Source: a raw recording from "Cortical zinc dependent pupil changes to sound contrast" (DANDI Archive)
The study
Awake head-fixed mice hear random chords of equal mean level but low or high contrast (narrow or wide spread of sound levels) while auditory cortex is imaged and the pupil filmed. The authors ask whether contrast affects pupil diameter and whether synaptic zinc matters, using the extracellular zinc chelator ZX1, ACSF vehicle and ZnT3 knockout mice.

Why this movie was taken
It is one trial of many, not chosen for its content, from a 42-day-old male wild-type C57BL/6J mouse after cortical ZX1 infusion. Two-photon imaging of right auditory cortex at 5 frames/s; viral GCaMP6f (CaMKII promoter, mainly excitatory neurons) brightens as calcium rises with firing. Left: fluorescence. Right: dF/F against each pixel's 25th percentile in the clip, black -6.2% to white +61.0%; field-wide mottling there can be depth shift, not firing. No sound 0-4 s; high contrast (40-70 dB) 4-14 s; low contrast (50-60 dB) 14-24 s; then no sound to 33.8 s. Motion-corrected by the authors, smoothed over three frames, borders cropped; bleaching not corrected. Scale not recorded; the picture may be rotated or mirrored; the eye is not shown.

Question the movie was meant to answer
Does fluorescence in this field change with sound onset, the contrast switch or sound offset, and if so where and when?

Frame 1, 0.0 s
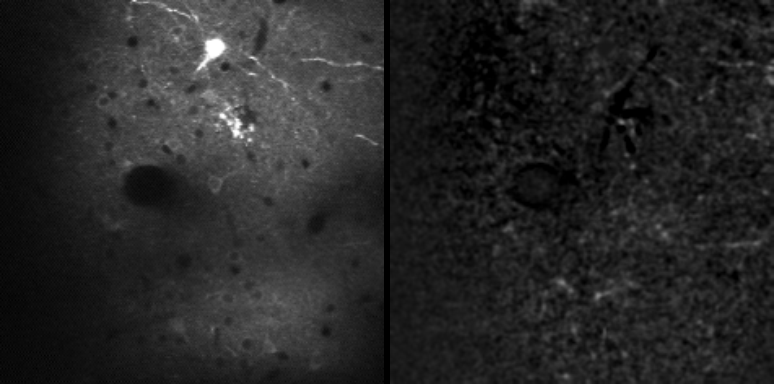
This is a patch of awake mouse auditory cortex, where mainly excitatory neurons carry GCaMP6f, whose fluorescence rises as firing lets calcium in. Healthy expressing neurons show as faint rings because the sensor stays largely out of the nucleus, and the haze between them is neuropil, the mesh of dendrites and axons. The small dark holes are probably unlabelled cell bodies or capillaries in cross-section, and the large dark oval is probably a blood vessel. One neuron is filled brightly through its soma and processes, which may mean heavy expression, so its brightness alone does not indicate firing. The nearby cluster of bright puncta could be a degenerating cell or autofluorescent debris.

Sound reaches these neurons through the thalamus and local circuits, and cortical neurons are known to adjust their gain to sound contrast. Synaptic zinc, co-released with glutamate at many cortical synapses, contributes to this gain control in other work; here ZX1 should be chelating it outside cells.

No sound is playing yet. Most of the neuropil sits near its baseline, with only a few faintly raised neurites. Dark arms around the puncta are below baseline, but a slight shift in depth or position could produce them, so I would not read them as reduced firing.

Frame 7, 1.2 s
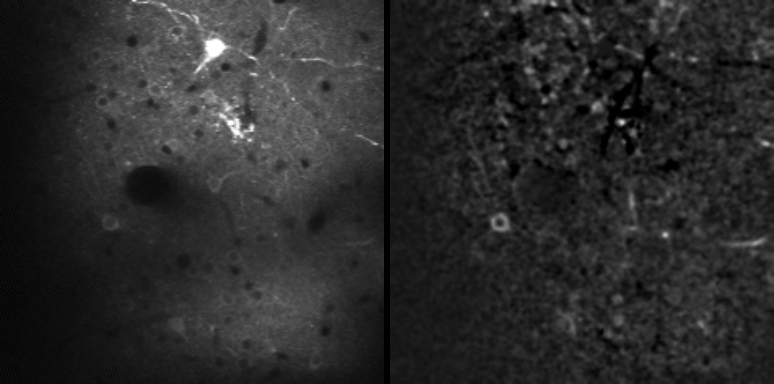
One neuron beside the large vessel has probably fired spontaneously, since no sound has begun. Its cytoplasm brightens as a ring around a dark nucleus, barely visible until 1.0 s and stronger by 1.2 s. That is the pattern expected when spikes open voltage-gated calcium channels and GCaMP6f outside the nucleus binds the incoming calcium. Such isolated firing is common in awake cortex, driven by ongoing recurrent input and by the animal's state.

The tissue also seems to move slightly in depth as this happens: from about 0.8 s light and dark mottling spreads around the bright neuron, and the puncta change shape. The same shift could bring the ringed cell into better focus, so a later decay while the tissue stays still would strengthen the firing interpretation.

Two thin neurites, one past the vessel and one farther across the field, stay raised from about 0.2 s. They may be active processes, or ones crossing the focal plane.

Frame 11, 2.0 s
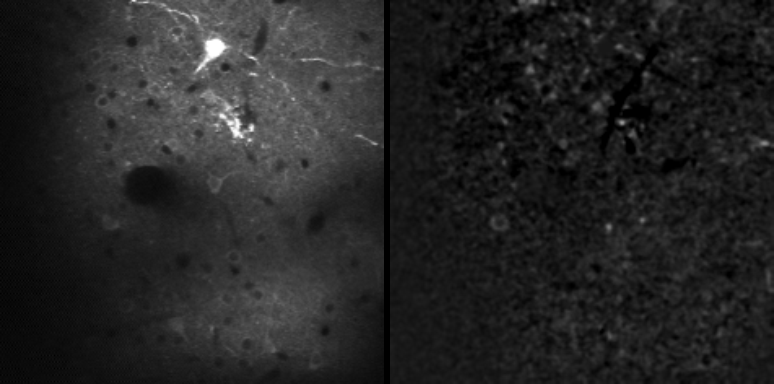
The neuron beside the large vessel is probably clearing its calcium after a brief bout of firing. Its ring fades steadily from 1.2 s and is only slightly above baseline by 2.0 s, a decay of several hundred milliseconds. That fits pumps and exchangers removing calcium while GCaMP6f releases it. Much of the fall comes while the mottling around the bright neuron persists, which favours firing over focus. The tissue is still settling, though, so some contribution from movement remains possible.

The two raised neurites fade mostly by 1.4 to 1.6 s, the farther one leaving a faint trace. Meanwhile a short process at the field's edge brightens from 1.4 s and dims by 2.0 s, and a few isolated puncta appear. These may be calcium signals in separate dendrites, spines or boutons, although three-frame smoothing can stretch a single-frame flicker. In this silent period, activity looks sparse and scattered, with no shared rise across the neuropil.

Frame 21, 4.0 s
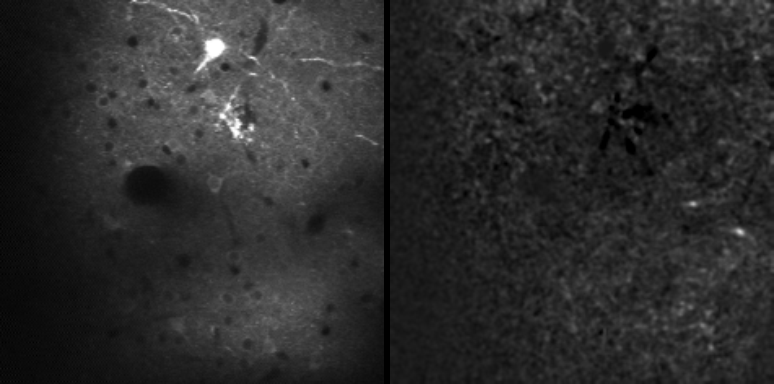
The cortex stays in sparse, unsynchronised activity through the end of silence, and sound begins only at this frame. The neuron beside the large vessel returns almost to baseline by about 2.6 s, completing the decay expected as calcium is cleared. A thin process near the field's edge stays faintly raised from 2.4 to 3.4 s, then fades, perhaps because calcium rose in one dendrite or axon.

At 4.0 s two short bright segments appear far beyond the vessel, with fainter puncta beyond them. They are absent at 3.6 s and only faint at 3.8 s. Because smoothing spreads a signal one frame backwards, this fits calcium entering dendrites or axons within the frame that contains the first chords, as an onset response would. Spontaneous firing could coincide by chance, but the tissue is fairly still, so processes drifting into focus are less likely.

The neuropil lifts by about 2% from 3.0 s, before sound, and levels off. It starts to rise again at 4.0 s, and only this second step could be driven by sound.

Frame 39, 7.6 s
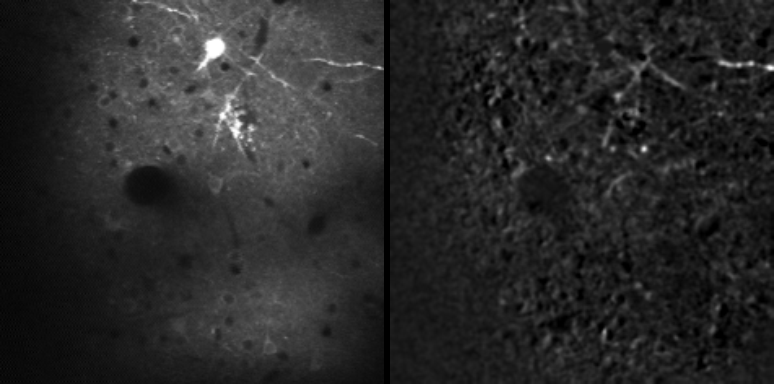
The cortex probably gives a weak response to the high-contrast onset. The neuropil climbs across much of the field from about 2% above baseline just before sound to 5% at 4.6 s, as expected if thalamic and local inputs drive calcium into many fine dendrites and axons. The two short segments that appeared with the first chords peak at 4.2 to 4.4 s and are gone by 5.2 s, a plausible course of calcium entry and clearance. The beaded process sharpens only at about 5.0 to 5.2 s, so a depth shift explains the earlier rise poorly. No cell body shows a clear ring of calcium.

The neuropil does not then simply adapt: it eases to about 3% by 5.4 s but is back near 5% at 6.0 s and 4% at 7.0 s. A spot beside the large vessel starts to rise at 4.0 to 4.2 s and stays roughly 20 to 40% above baseline through 7.6 s. It may be one sound-driven process, although a small displacement of the vessel wall could also expose it.

At 7.6 s several neurites sharpen together, amid mottling and darker neuropil. The formerly dark arms around the puncta now appear as bright processes, which supports depth movement over synchronous firing.

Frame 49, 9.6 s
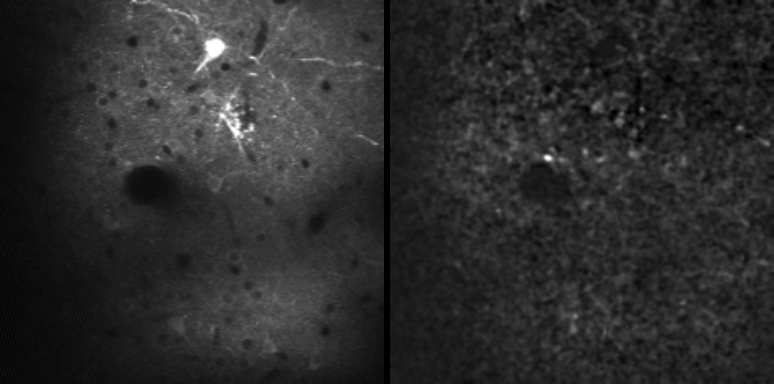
Midway through the high-contrast chords, no cell body develops a clear calcium ring. The neuropil fluctuates between about 2 and 4% above baseline, most visibly near the large vessel at 8.6 to 9.0 s, amid renewed mottling.

The tissue appears to move in depth and partly back. The neurites around the puncta and the long beaded process fade together by 8.2 s, partly return at 8.6 s, and are largely gone by 9.6 s, when the fluorescence image also shows them thinner or broken up. Unrelated processes changing together in this way fit movement, perhaps from the mouse shifting or breathing, better than synchronous firing.

The spot at the large vessel's edge behaves differently. It has stayed raised since sound began, dims somewhat around the shift at 7.6 s, then strengthens from 8.2 s to nearly 50% above baseline at 9.6 s as the neurites come and go. Sustained or repeated calcium entry into one dendrite or bouton driven by the chords would do this. Its sensitivity to the shift means a small displacement of the vessel wall could still contribute.

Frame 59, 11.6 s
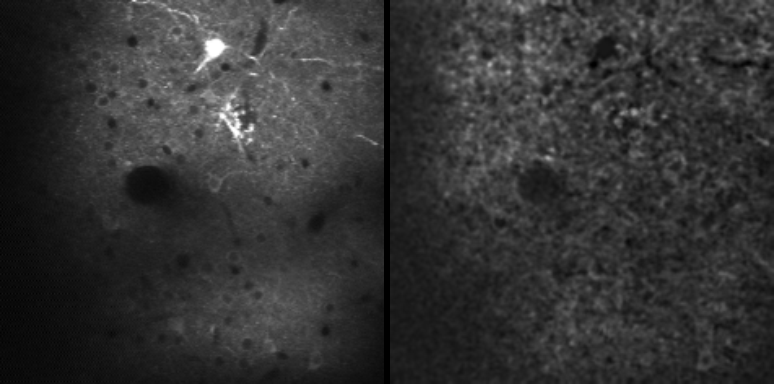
The cortex shows a broad rise in neuropil signal, from about 3% above baseline at 11.0 s to 7% at 11.6 s, strongest between the large vessel and the bright neuron. The high-contrast chords have been running for over seven seconds and the switch is still ahead, so this is not an onset or switch response. Shared synaptic input or a change in arousal could raise calcium across many fine processes. The field shows little of the mottling seen in earlier shifts, although the long beaded process falls below baseline from about 10.6 s and faint cell outlines emerge, so some depth movement may contribute.

Earlier, a process running from the puncta toward the large vessel brightens at 10.2 to 10.6 s and is gone by 11.0 s. Calcium entering one neurite could do this, but the puncta's arms sharpen with it, which favours a focus change.

The spot at the vessel's edge stays bright through 11.2 s, then falls to about half by 11.6 s while the surrounding neuropil rises. Its process may be clearing calcium, or the vessel wall, whose dark outline becomes compact again, may have moved over it. No cell body shows a clear, strong calcium ring.

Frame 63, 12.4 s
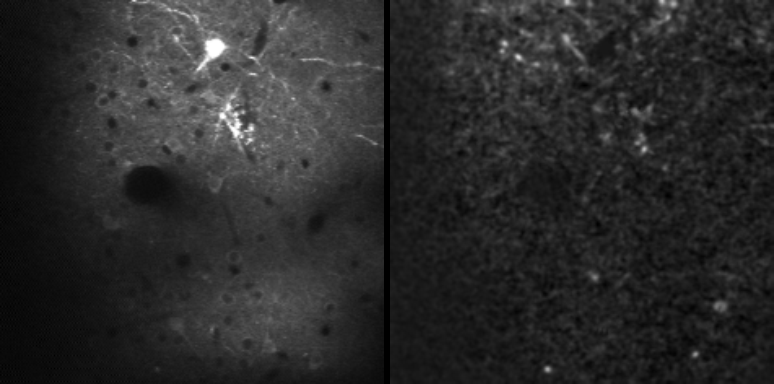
The cortex reaches a brief, shared peak of activity at 12.0 s. The neuropil climbs to about 8% above baseline across nearly the whole field, then falls to about 3% by 12.4 s. A distant neuron, across the field from the large vessel, probably fires with it: its cytoplasm brightens as a compact ring around a darker nucleus from 11.8 s, peaks near 50% at 12.0 s and dims by 12.4 s, as expected when spikes let calcium in and pumps then clear it. Many isolated puncta flash at the same moment, including two between this cell and the vessel. They may be active spines, boutons or dendrites cut in cross-section.

Cell, puncta and neuropil rising and falling together suggest a burst of shared input. It comes eight seconds into the high-contrast chords and two seconds before the switch, so one chord, spontaneous cortical activity or a change in arousal could drive it, but not a contrast transition. Some movement accompanies it, because the puncta cluster's pattern changes and neurites near the bright neuron stay raised. The long beaded process, which sharpens in depth shifts, does not brighten strongly here, so movement alone is unlikely. Smoothing blurs the exact order of these events.

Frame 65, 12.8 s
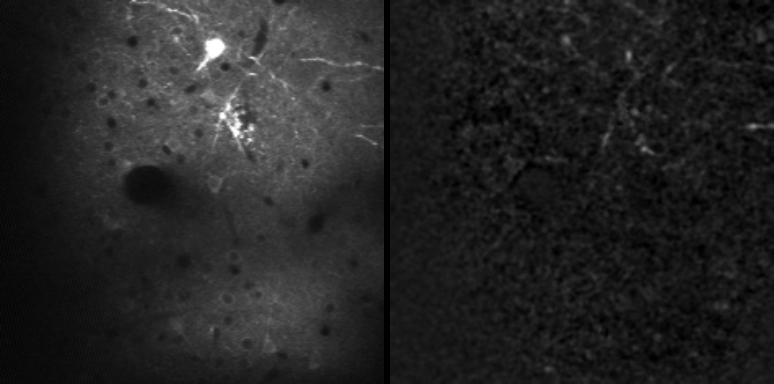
The shared burst ends. The distant neuron probably finishes clearing calcium: its ring is already faint at 12.6 s and essentially gone by 12.8 s, so the signal lasts roughly a second in all, plausible for a brief burst read by GCaMP6f. The isolated puncta on its side of the field fade over the same interval, leaving no sustained response as the high-contrast chords continue.

The neuropil falls smoothly from about 3% above baseline at 12.4 s to baseline at 12.8 s, in every part of the field. Calcium clearing from the many fine processes that shared the burst would produce such a drop, and the tissue structure lies close to its usual position, so a large shift is not needed to explain it. Smaller displacement is still visible: a paired dark and light edge forms along the vessel wall, the process running from the puncta towards the vessel and a separate neurite at the field's edge sharpen, and those near the bright neuron fade. The contrast switch is still ahead.

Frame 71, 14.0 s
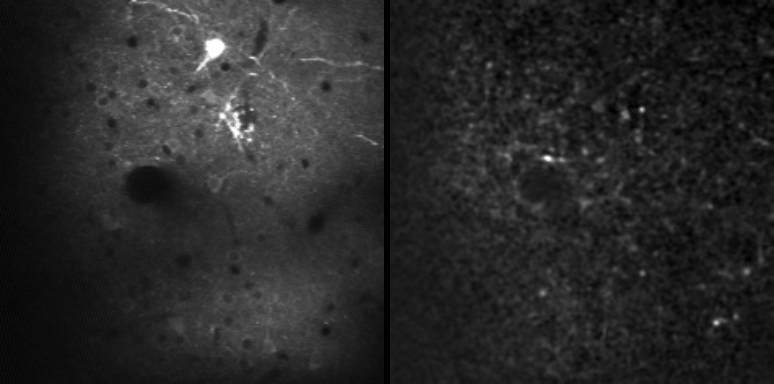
Calcium signal rises again in the neuropil around the large vessel, but the rise begins at about 13.4 to 13.6 s, before the switch to low contrast at 14.0 s. Smoothing may mix the first post-switch frame into the last picture, but cannot explain the earlier lift. Spontaneous input, arousal or continuing high-contrast chords could drive it.

Tissue movement is small but present: the dark rim along the vessel fades by 13.8 s, the process from the puncta towards the vessel disappears by about 13.6 s, and the cluster resolves into compact spots.

The spot beside the vessel wall, which had dimmed almost to baseline by 12.4 to 12.6 s, recovers steadily from 13.0 s to about 50% above baseline at 14.0 s, now as a short process. It grows as the dark rim vanishes, so calcium entry driven by the continuing chords and the wall moving aside would look alike. Because its recovery starts a second before the switch, it is not a switch response. A few distant puncta brighten from 13.6 s, perhaps active spines or boutons. No cell body shows a clear calcium ring.

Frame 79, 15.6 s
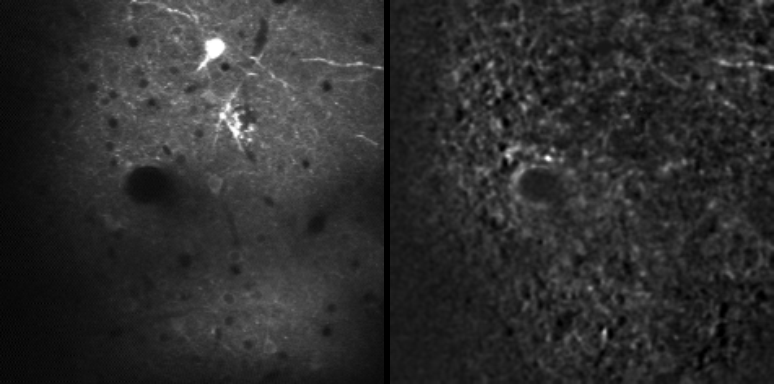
The cortex shows no clear field-wide response to the switch to low contrast, and the tissue moves just after it. By 14.6 s the branching process between the bright neuron and the puncta, the puncta's arms and the long beaded process all sharpen together amid strong mottling, and the fluorescence image shows extra lengths of neurite. Separate cells firing would not bring so much structure into view at once, so a depth shift is the better reading. It eases by 15.0 to 15.4 s and partly returns at 15.6 s. The mouse may have moved in reaction to the switch, but similar shifts occurred without one.

The short process beside the vessel dims at 14.6 to 14.8 s and recovers by 15.0 s as the tissue settles, which favours a focus effect over fresh calcium entry. A spot beyond the puncta starts to rise at about 14.2 s, peaks at 14.8 s and then weakens but stays above baseline at 15.6 s. Its peak coincides with the shift, yet it outlasts it, so one dendrite or bouton may have become active after the switch. The distant puncta present before the switch are gone by 14.6 s.

The neuropil climbs gradually, from about 2% above baseline at 14.0 s to 4 to 5% at 15.6 s, continuing a rise that began before the switch. Delayed synaptic input could add to it, but the mottling leaves this uncertain. No cell body shows a clear calcium ring.

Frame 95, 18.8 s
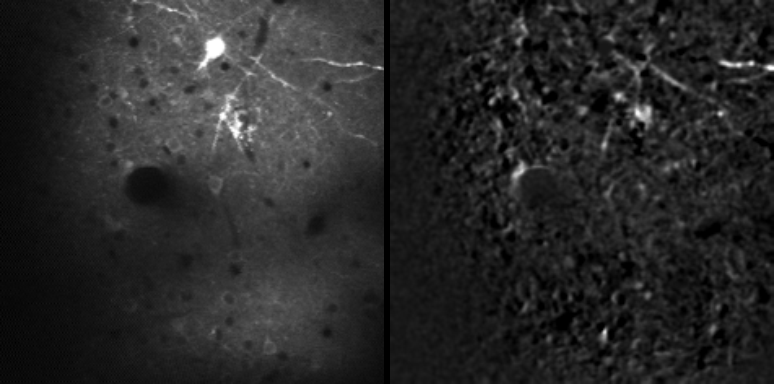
The cortex stays without a field-wide response locked to the switch, but about three seconds into the low-contrast chords one structure beside the puncta gives a strong, slower signal. A compact body with short arms brightens between 16.6 and 17.2 s, peaks near 17.8 s and is weaker by 18.2 s, while the tissue is fairly still. That favours calcium rising in a cell or thick process over a focus shift. It sits at the dark gap in the cluster, where low baseline exaggerates dF/F, and if these are remains of a damaged cell, faulty calcium handling could also produce a slow rise.

The spot beyond the puncta that rose after the switch stays raised throughout, even when the tissue is still, and strengthens to almost 40% at 18.4 s. One process may therefore be active during low contrast. Two compact spots are bright from 17.8 to 18.8 s, and the neuropil lifts to about 5% at 18.2 to 18.4 s, most in the tissue beyond the large vessel. With little mottling until 18.2 s, weak shared input is plausible, though slow drift could contribute. The short process beside the vessel fades from 17.2 s, before the tissue moves, which fits calcium clearing.

By 18.8 s the branching process, puncta arms and beaded process sharpen together and one side of the vessel wall brightens, so depth has shifted again.

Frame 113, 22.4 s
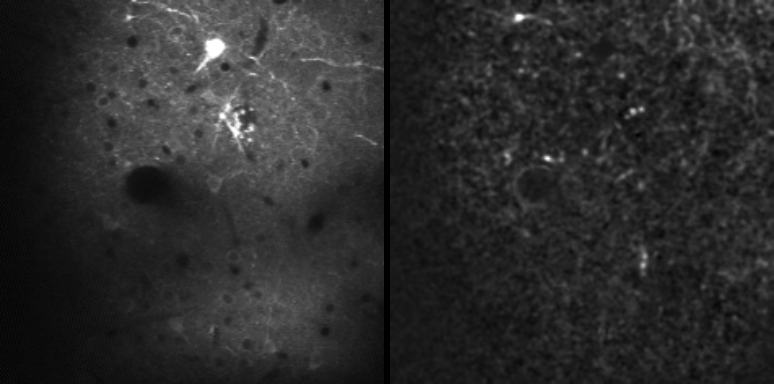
About five to eight seconds into the low-contrast chords, individual cells and processes are active at separate times, with no shared response. At 19.2 to 19.4 s a neurite crossing the focal plane in several segments becomes very bright, even in the fluorescence image, then is much weaker by 20.0 s and gone by 20.6 s. The neighbouring beaded process does not brighten with it, which favours calcium entering one dendrite or axon over a simple focus shift.

A triangular, probably pyramidal neuron far beyond the vessel shows its cytoplasm and apical dendrite from 19.6 s, most clearly at 19.8 s, stays faintly raised to about 21.4 s and fades by 21.8 s. A short burst of firing is plausible, but the signal is weak and the tissue is moving.

The branching process, puncta arms and compact body vanish together at 20.6 s, partly return at 21.2 s and are gone by 22.4 s, so depth is still oscillating. If this is the body I described near 17.8 s, its co-movement weakens my calcium reading. The spot by the vessel is bright again from 20.2 s and the spot beyond the puncta remains raised, dipping near 20.4 s. Both persist through these shifts, so local calcium remains possible in each.

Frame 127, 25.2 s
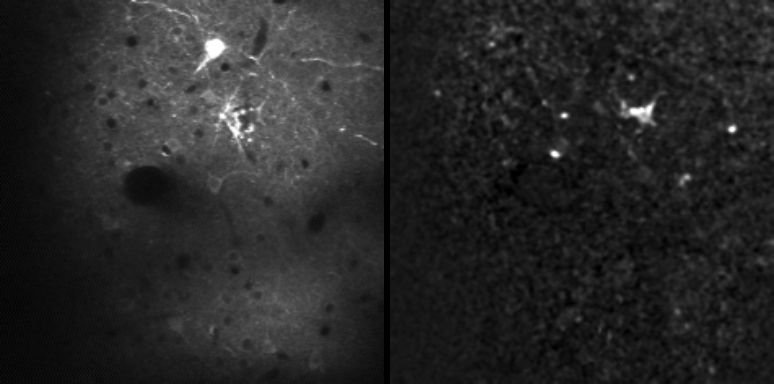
The cortex probably responds as sound stops at 24.0 s. The neuropil jumps across nearly the whole field from about 2% above baseline at 23.6 s to 5 to 6% at 24.0 s, then falls to about 1% by 25.2 s. Several puncta far beyond the vessel rise with it: trace signal at 23.8 s fits smoothing of a rise in the 24.0 s frame, and they are strongest at 24.2 s and mostly gone by 25.2 s, so calcium probably enters dendrites or boutons at offset. Offset responses are common in the auditory cortex of awake mice (PMC8057817). The beaded process does not sharpen and there is little mottling, so movement explains this poorly, but arousal or chance timing remains possible. No clear calcium ring appears in a cell body.

The compact body beside the puncta was already brightening by 23.0 to 23.4 s, before offset. It broadens abruptly at 24.0 s with the neuropil, peaks near 24.4 s, then narrows but stays bright at 25.2 s. Calcium in a damaged cell or glial cell is possible, and its changing outline means movement may contribute.

The spot beside the vessel starts to dim at 23.4 s and reaches baseline by 25.0 s. Losing sound-driven input would complete such a fall but cannot explain its start. The spot beyond the puncta is already at baseline by 23.4 s. Two separate spots near the vessel are bright at 25.2 s.

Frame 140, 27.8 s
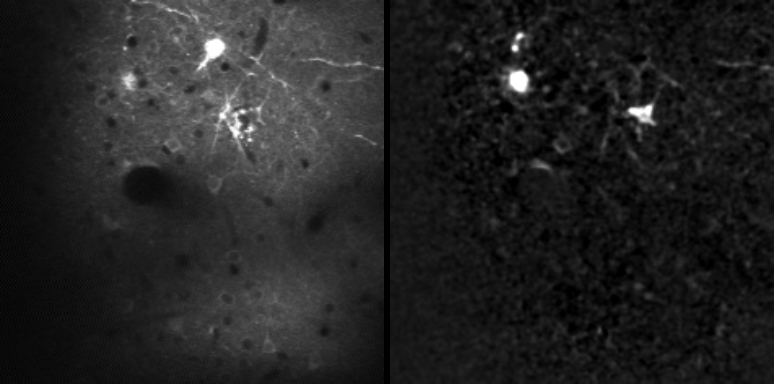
More than three seconds after sound ends, a compact structure on the far side of the bright neuron from the beaded process probably takes up a large amount of calcium. It is absent at 27.0 s, bright at 27.4 s and larger at 27.8 s, when a fuzzy patch also shows in the fluorescence image. Puncta lined up beside it brighten too and may belong to the same cell. Its signal is solid rather than ringed, so it could be a soma cut above its nucleus or a dense dendritic tuft. The delay argues against a direct offset response.

Depth is shifting again: from 27.0 s the puncta arms return, then the branching process and vessel rim brighten. That could account for the faint cell ring near the vessel at 27.8 s, but less easily for so strong a signal.

Earlier, in quieter tissue, a neuron far beyond the vessel brightens as a ring at 26.0 to 26.4 s and fades by about 27 s, which fits brief spontaneous firing in silence. The spots beside the vessel and along a distant neurite fade by 26.4 s, consistent with local calcium clearing. The compact body stays bright throughout, longer than a brief firing burst would predict, so slow calcium or lasting displacement remain possible.

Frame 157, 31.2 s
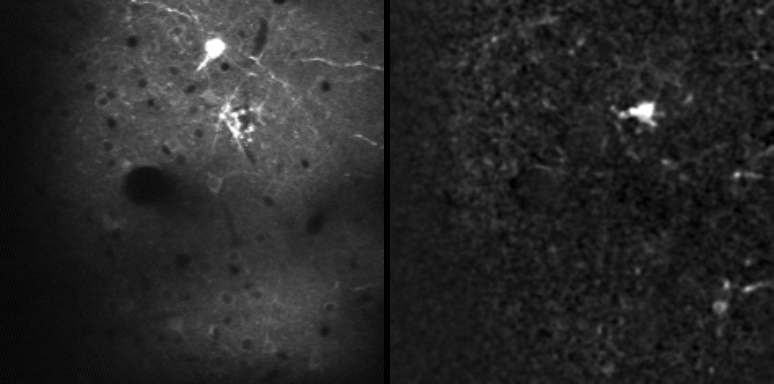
Seven seconds into silence, the cortex still shows scattered local activity, with no sign of a sustained offset response. The compact structure that flared at 27.8 s is almost back to baseline by 28.4 s. Its neighbouring puncta dim more slowly and are gone by 29.0 s. A rise and fall of about a second fits a brief burst and calcium clearance, although the faint ring near the vessel vanishes with it, so movement may have hastened the fall.

By 31.2 s the distant neuron that fired at about 12 s brightens again as a small ring, more weakly, with a process near it and neurite segments at the field's edge. Its ring also shows faintly around 30.4 to 30.6 s. The same cell raising calcium with and without sound suggests ongoing cortical activity rather than a chord response. The neuropil lifts and the vessel's outline changes too, so some of these structures may be entering focus. A faint ring nearer the vessel at 29.6 to 30.0 s is equally uncertain.

The compact body beside the puncta never returns to baseline: it narrows to two spots by 29.6 to 30.6 s, then broadens strongly at 31.2 s. Renewed calcium entry, perhaps in a damaged cell, or displacement could explain this.

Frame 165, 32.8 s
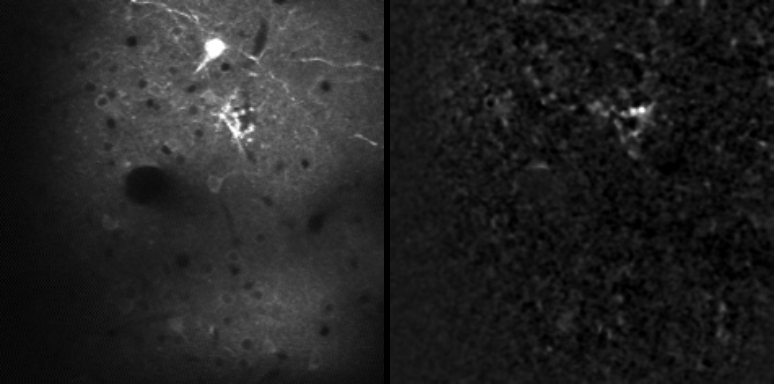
Several separate structures brighten together and briefly, nearly seven and a half seconds into silence, which fits either a short spontaneous burst or a small depth excursion. At 31.4 s the compact body reaches its broadest form, about twice its baseline fluorescence, with an extra patch beside the puncta in the fluorescence image. A branching process, several spots and the neurite segments at the field's edge brighten with it, and the ringed distant neuron stays raised. Most have dropped sharply by 31.8 s, fast for calcium clearance across so many structures. However, the beaded process and the vessel rim, which changed in earlier shifts, stay almost unchanged and mottling is mild, which slightly favours a burst. Movement in another direction is not excluded.

The compact body then narrows through 32.0 s to two spots by 32.6 to 32.8 s, as it did around 30 s, while thin arms appear around the cluster's dark gap. Returning to the same form fits either repeated displacement or one structure taking up and clearing calcium again.

By 32.8 s mottling, a light vessel rim and a faint ring around one cell on the vessel's side of the field suggest the focus is shifting slightly.

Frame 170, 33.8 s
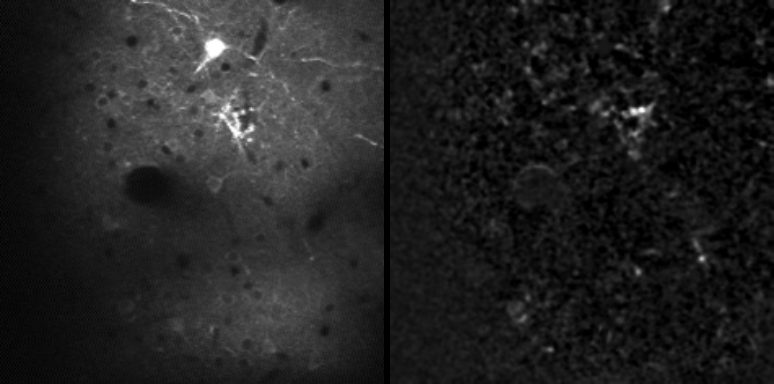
Nearly ten seconds into silence, many separate cells and processes beyond the large vessel brighten almost together, so this is probably a brief spontaneous burst, with another depth shift as the alternative. A neurite ending in a bright spot appears faintly at 33.0 s, is strong at 33.2 to 33.4 s, even in the fluorescence image, and is much weaker by 33.8 s. The ringed neuron that brightened near 26.2 s rises again with it, along with two puncta and a pair of edge neurites different from those seen around 31 s. The rings and decay fit calcium entry and clearance. The beaded process stays at baseline and the compact body beside the puncta keeps its two-spot form, which argue against a large displacement. However, the large vessel's rim grows from 33.4 s, mottling is moderate, and smoothing hides the order of onsets.

Across the trial, brief signals coincide with sound onset and offset and are not well explained by movement, while the switch to low contrast brings no clear shared response. Comparable bursts occur at other times, with and without sound. One trial cannot prove the link or reveal ZX1's effect.

